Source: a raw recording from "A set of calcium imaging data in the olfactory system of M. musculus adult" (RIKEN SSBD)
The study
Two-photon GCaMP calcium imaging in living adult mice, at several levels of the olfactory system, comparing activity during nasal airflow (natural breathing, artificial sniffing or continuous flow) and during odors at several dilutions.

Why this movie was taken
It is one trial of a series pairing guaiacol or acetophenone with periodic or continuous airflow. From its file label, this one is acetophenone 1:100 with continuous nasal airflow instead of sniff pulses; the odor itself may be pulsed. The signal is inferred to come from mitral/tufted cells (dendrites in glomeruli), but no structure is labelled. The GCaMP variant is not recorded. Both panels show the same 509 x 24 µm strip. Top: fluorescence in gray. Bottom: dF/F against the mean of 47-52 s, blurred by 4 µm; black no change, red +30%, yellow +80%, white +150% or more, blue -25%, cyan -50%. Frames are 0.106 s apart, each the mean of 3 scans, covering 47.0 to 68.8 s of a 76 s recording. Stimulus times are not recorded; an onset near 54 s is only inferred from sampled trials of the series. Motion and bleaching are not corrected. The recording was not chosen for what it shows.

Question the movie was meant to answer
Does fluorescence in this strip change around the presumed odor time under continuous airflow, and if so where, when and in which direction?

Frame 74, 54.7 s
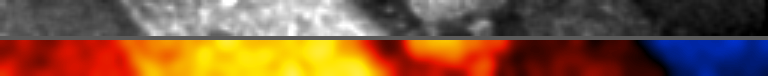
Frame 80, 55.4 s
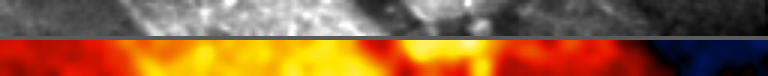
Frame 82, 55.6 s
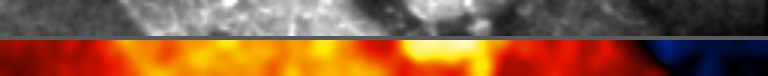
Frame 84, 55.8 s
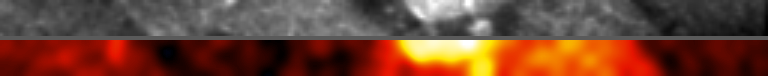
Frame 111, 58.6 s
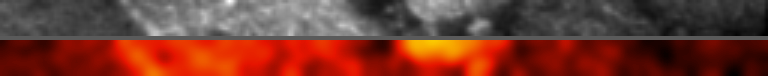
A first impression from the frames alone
Neighbouring putative glomeruli share one period but settle into near-antiphase. Seen: both territories rise within about 0.1 s of each other at the start. Later, the territory across the gap is high when the bright neuropil is near or below baseline (55.8, 56.9, 57.6, 58.7 and 59.4 s), and at 60.7 s it is still strongly raised while the bright neuropil is already negative. Inference: the relation changes from near-joint recruitment to alternation, so a fixed receptor delay may not be enough. Candidates are lateral inhibition that builds up, dose- and adaptation-dependent latency, or one glomerulus following the odor-off half of each pulse or a contaminant in the alternate air stream.

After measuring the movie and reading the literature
Odor-driven glomeruli start together, then alternate
In one mouse's smell centre, neighbouring patches of tissue that light up almost together on the first pulse of an odor alternate from the second pulse onward, and two of those patches already alternate to puffs of plain air.

The tests that would settle mechanism cannot be run: valve times, pulse-width changes, sensory-terminal imaging, inhibitor block and a second mouse are all missing. What follows is timing in six trials of apparently one field.

The reader's observation is real. In movie 145 the bright neuropil (N) and the patch across the gap (G) each make ten peaks 0.60 s apart, with no rhythm before odor. On pulse 1 G reaches half-height 87 ms after N, on pulse 2 243 ms, and then 263-315 ms, about half a cycle. Their correlation goes from +0.91 to -0.90.

G's jump exceeds 130 ms in 5 of 6 movies counting this one. The sixth, 152, shows 95 to 178 ms on a weak signal, and its model fit finds no shift. Near-antiphase of G is confined to the two acetophenone/continuous-flow trials; with guaiacol its correlation with N is -0.65, -0.49 and -0.05. None of 1,412 fixed-latency simulations, including slow kernels, saturation and the three-scan averaging, reproduced an onset lag under 115 ms with a later lag over 230 ms; the largest lag change was 123 ms. Unclipped pixels give the same result, and image motion is under 0.1 pixel. Averaging, blur and excerpting therefore do not explain it.

Territory T is different. It alternates with N in 6 of 6 movies (r -0.90 to -0.94), and in 2 of 2 periodic-flow movies it already alternates to air alone before odor, at 285 and 274 ms. Its fitted shifts are inconsistent, so a fixed delay may suffice. That alternation is mostly a standing property of these tissues and not a product of acetophenone or continuous flow.

I therefore favour glomerulus-specific timing plus an early latency change in G. Whether receptor adaptation or inhibition left by pulse 1 causes it is untested. Lateral inhibition from N is plausible, but a larger N response to guaiacol goes with less G antiphase, and G and T do not rebound when N falls to -49% at the end. A pure odor-off response is excluded by G's prompt first rise; a mixed one is not.

The record names no paper. The probable source, Iwata et al. 2017 (cited in PMC7378796), could not be opened, and its title suggests that glomerular phase is its subject. The nearest paper I opened, PMC8059884, reports glomerulus-specific latencies and reorganisation over successive inhalations in glutamate input; PMC12236928 reports early glomeruli inhibiting later ones. This is a new case of a known kind, and the rapid shift in G is the less expected part.

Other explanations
(a) Lateral inhibition from N or a shared inhibitory pool (about 25% as main cause; untested). For: G, P, T and E share one late phase in 145 and 146 (277-309 ms); the jump follows the first volley. Against: N-T alternation exists with air alone; with guaiacol N is larger but G is less, not more, in antiphase; after the last pulse N falls to -49% and G and T decline rather than rebound.
(b) Odor-off response or contaminant in the alternate stream (about 10%; untested, valve times and pulse width unknown). For: half-cycle lag; G's last peak is 0.31 s after N's last. Against: G rises about 0.09 s after N on pulse 1, so a pure off-response is excluded; a mixed on-then-off one is not.
(c) Fixed delay with slow decay or indicator saturation: about 5% for G; quite possible for T.
(d) Motion, sampling or display artefact: below 2%. Averaging three scans (0.106 s) limits timing to a few tens of ms and was included in the simulations; the 4 um blur of the lower panel was avoided by using the gray panel; the excerpt contains the whole train.
The reader's 'fixed receptor delay may not be enough' holds for G in 5 of 6 movies, not for T; slow build-up is not supported, as most of the change is complete by pulse 2-3.

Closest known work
Nearest opened: PMC8059884 (passages): glutamate onto mitral/tufted dendrites; glomeruli given the same odor differ in onset latency, successive inhalations facilitate, adapt or suppress, and the glomerular pattern decorrelates from the second 387 ms bin. Left as new: a pulse-by-pulse timing jump in one glomerulus towards near-alternation with a neighbour.
PMC12236928 (opened at passages): early glomeruli inhibit later ones within a sniff, for over 180 ms; supports rival (a), but does not concern change over pulses in the passages read.
PMC7378796 (opened at passages): sniff-locking in sensory and output neurons, compared with Iwata; same air-locked timing.
PMC3610170 (opened at passages): anesthetized glomerular responses predicted well by summed sniff-triggered averages of changing amplitude; G departs from that.
PMC6397952 (opened at passages): concentration-change cells likened to on/off (abstract); a lead for rival (b).
PMC6597857 and PMC8127944: opened, search words not matched.
Iwata 2017: not opened, probable source.

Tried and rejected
Phase fit on pulse 1 alone: distorted by the summing onset; half-rise timing used. Common kernel with free gain per pulse: overfits (alternating gains), reaching R2 0.92 for G in 145 without any shift; replaced by exponential gains. A first narrow simulation moved lag by at most about 45 ms; a wider one reached 123 ms, so the earlier limit is withdrawn. Motion, duplicates and clipping rejected. Alternation peculiar to continuous flow: rejected for N-T. Gradual drift to antiphase: rejected as the main change. Not run because not possible here: raw 35 ms scans, varied pulse width or period, sensory terminals, GABA block, a second mouse.

